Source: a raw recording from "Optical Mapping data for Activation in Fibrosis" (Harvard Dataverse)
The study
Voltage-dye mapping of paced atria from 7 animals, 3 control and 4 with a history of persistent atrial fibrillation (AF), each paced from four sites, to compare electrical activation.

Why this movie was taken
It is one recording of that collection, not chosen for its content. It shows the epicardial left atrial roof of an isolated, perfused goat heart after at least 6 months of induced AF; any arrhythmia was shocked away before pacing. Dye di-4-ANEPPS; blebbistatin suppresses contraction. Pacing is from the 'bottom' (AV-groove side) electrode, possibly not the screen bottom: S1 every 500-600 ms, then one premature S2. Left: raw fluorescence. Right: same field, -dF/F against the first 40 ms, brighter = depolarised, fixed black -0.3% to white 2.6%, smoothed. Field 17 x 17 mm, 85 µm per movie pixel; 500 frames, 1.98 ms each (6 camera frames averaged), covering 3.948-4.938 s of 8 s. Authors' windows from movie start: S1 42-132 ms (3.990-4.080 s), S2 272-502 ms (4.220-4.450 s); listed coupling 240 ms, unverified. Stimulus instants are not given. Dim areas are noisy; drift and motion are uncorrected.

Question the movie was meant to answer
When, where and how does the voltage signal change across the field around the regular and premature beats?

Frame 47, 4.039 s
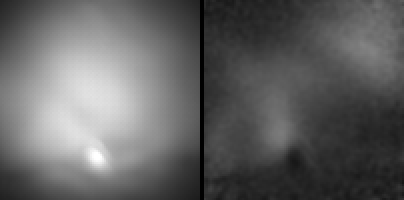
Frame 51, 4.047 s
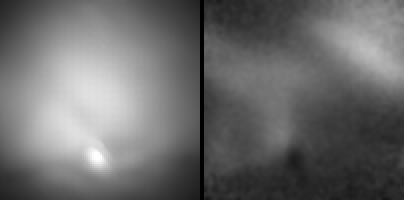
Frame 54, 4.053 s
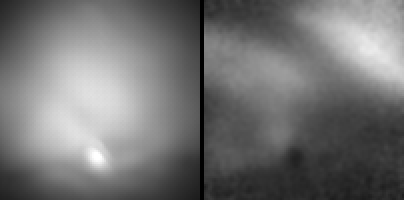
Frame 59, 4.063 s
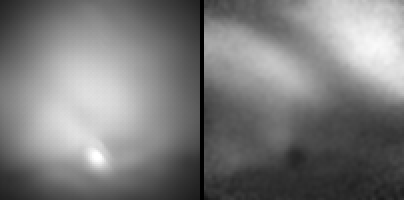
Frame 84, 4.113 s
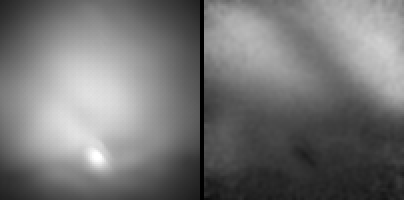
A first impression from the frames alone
The second band is recruited in the opposite direction by S2, after a jump of about 70 ms across the strip. Seen: S1 builds this ridge from the middle of the roof toward the corner, almost together with the first band. S2 leaves it near baseline while the first band is strongly depolarised (4.343-4.371 s), then fills it from the corner inward (4.400-4.432 s). The fixed strip therefore separates nearly synchronous tissue in S1 and strongly asynchronous tissue in S2. Inference: functional block on the usual route with late entry from around or outside the margin; a rate-dependent weakness at the strip would fit.

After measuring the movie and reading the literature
Early beat enters one atrial band from behind
In one goat atrium with a history of fibrillation, a single early extra beat reached one muscle band about 70 milliseconds after its neighbour and in the reverse of the usual direction; the source paper appears to describe this as a new line of block.

What could not be tested comes first. The movie holds one regular and one premature beat. No repeat beats, other couplings or other sites of this heart were available, so a rate threshold cannot be shown. The cause and the route outside the field are untested.

The observation is real in the one S2 beat recorded. In the regular beat the roof below the bands fires first, and both bands follow 30-40 ms later. The second band's inner end leads its corner by about 21 ms. In the premature beat the inner end lags by about 18 ms. The order holds at every threshold, in the unnormalised panel, and after light from neighbouring areas is subtracted, even at exaggerated shares. On maximum-slope timing the regular beat is flatter, so its sign is firmer than its size.

Site pairs about 3 mm apart across the strip differ by 63-81 ms in S2 and 6-28 ms in S1. Strip pixels carry two upstrokes that a mixture of the two flanks explains. Two-millisecond averaging, smoothing, motion and clipping cannot produce this; baseline choice shifts amplitude, not order. The one-second excerpt does limit the count to one S2 beat.

The interpretation needs correction. The strip is not the usual road into the second band, which in S1 is entered from below. In S2 the proximal response is half size and fades near row 50. The usual entry thus fails at a lower boundary, and the strip also keeps out the first band's wave. The second band waits until a wave enters at the left edge and sweeps inward, reaching the strip side last. Functional block with late entry is the best account, about 80%. Similar APD80 on both bands gives no support to longer refractoriness. Whether the late wave weakly enters the proximal area is equivocal.

Among bottom-paced movies this is 1 of 6, and 1 of 4 with AF history; I claim nothing about AF hearts as a group. G19013 also has moderate steps that grow in S2, without reversal.

The nearest paper is the source itself, opened in full. It describes a lower line of block in both beats and, in S2, a new line at about 45 degrees that 'changes the activation pattern dramatically', absent with left pacing. The figure was not viewable, so its identity with this movie is inferred. Late activation behind a premature block line is also known from canine infarct border zones. What remains new is descriptive: the delay, the reversal, the left-edge entry and the two boundaries.

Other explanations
1. Very slow conduction across the strip, about 8%. For: 67 ms over about 0.8 mm is possible in principle. Against: the late wave begins at the left edge and reaches the strip side last.
2. An independent late beat or separate off-field source for the second band, about 8%. For: the origin is outside the field and there is only one S2 beat. Against: a single late beat, with no further activity in the movie.
3. Optical blur or depth mixing making the step, under 3%. For: shoulder and double upstrokes on the strip are explained by mixing. Against: mixing smooths a step, and each flank has its own single large upstroke; the S1 order survives subtraction of blur.
4. Motion, averaging, filtering or display, under 1%. Shift at most 0.1 px, no white clipping, same order in the raw panel; six-frame averaging (2 ms) and 1.4 ms smoothing are far shorter than 20-70 ms.
5. Deep or endocardial breakthrough feeding either band: cannot tell. No rise is seen between the proximal area and the first band at frames 172-180 beyond about r55,c45, so how the first band was reached in S2 is unseen. Compatible with the main explanation.

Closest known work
NEAREST: PMC8496790 (opened in full): same experiment, very probably the same recording; reports the S2-only diagonal block and dramatic pattern change. Left as new: the size of the step (63-81 ms), the reversal of the second band, entry from the left edge, and the fading proximal response.
PMC4533242 (passages opened): canine infarct border zone; a premature beat makes a block line, waves go round and activate the far side late, then break through in reverse. Same mechanism; differs in ventricle, infarct and established re-entry.
PMC9390318 (passages opened): human right atrium; programmed extrasystoles raise conduction block from 1.4 to 8.5%, with lines on maps. Same class; no such reversal in the passages read.
PMC4267181 (passages opened): simulation of premature-impulse block at coupling heterogeneities; mechanism only.
PMC7074567 (search abstract only): spontaneous extrasystoles raise delay and block.
PMC4729779 and PMC7496276: not in the open collection.

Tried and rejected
Blur making the S1 order: rejected; survives subtraction with fitted and exaggerated shares; an earlier version with a zero proximal share was uninformative. Motion, clipping, averaging: rejected. Longer APD in the second band as sole cause: not supported; APD90 is longer there (204-210 against 182-184 ms), but the first-band value is cut short by its earlier S2 upstroke. Re-entry into the proximal area: no clear regenerative deflection, not excluded. General property of bottom pacing: absent in 5 of 5 other movies at the 40 ms level, apart from 2.4% of pixels in G19013. Deconvolution of the strip: the two-flank mixture fits, so no sequential activation inside it was found, but this cannot exclude hidden slow conduction. Viewing Fig 6: not available.

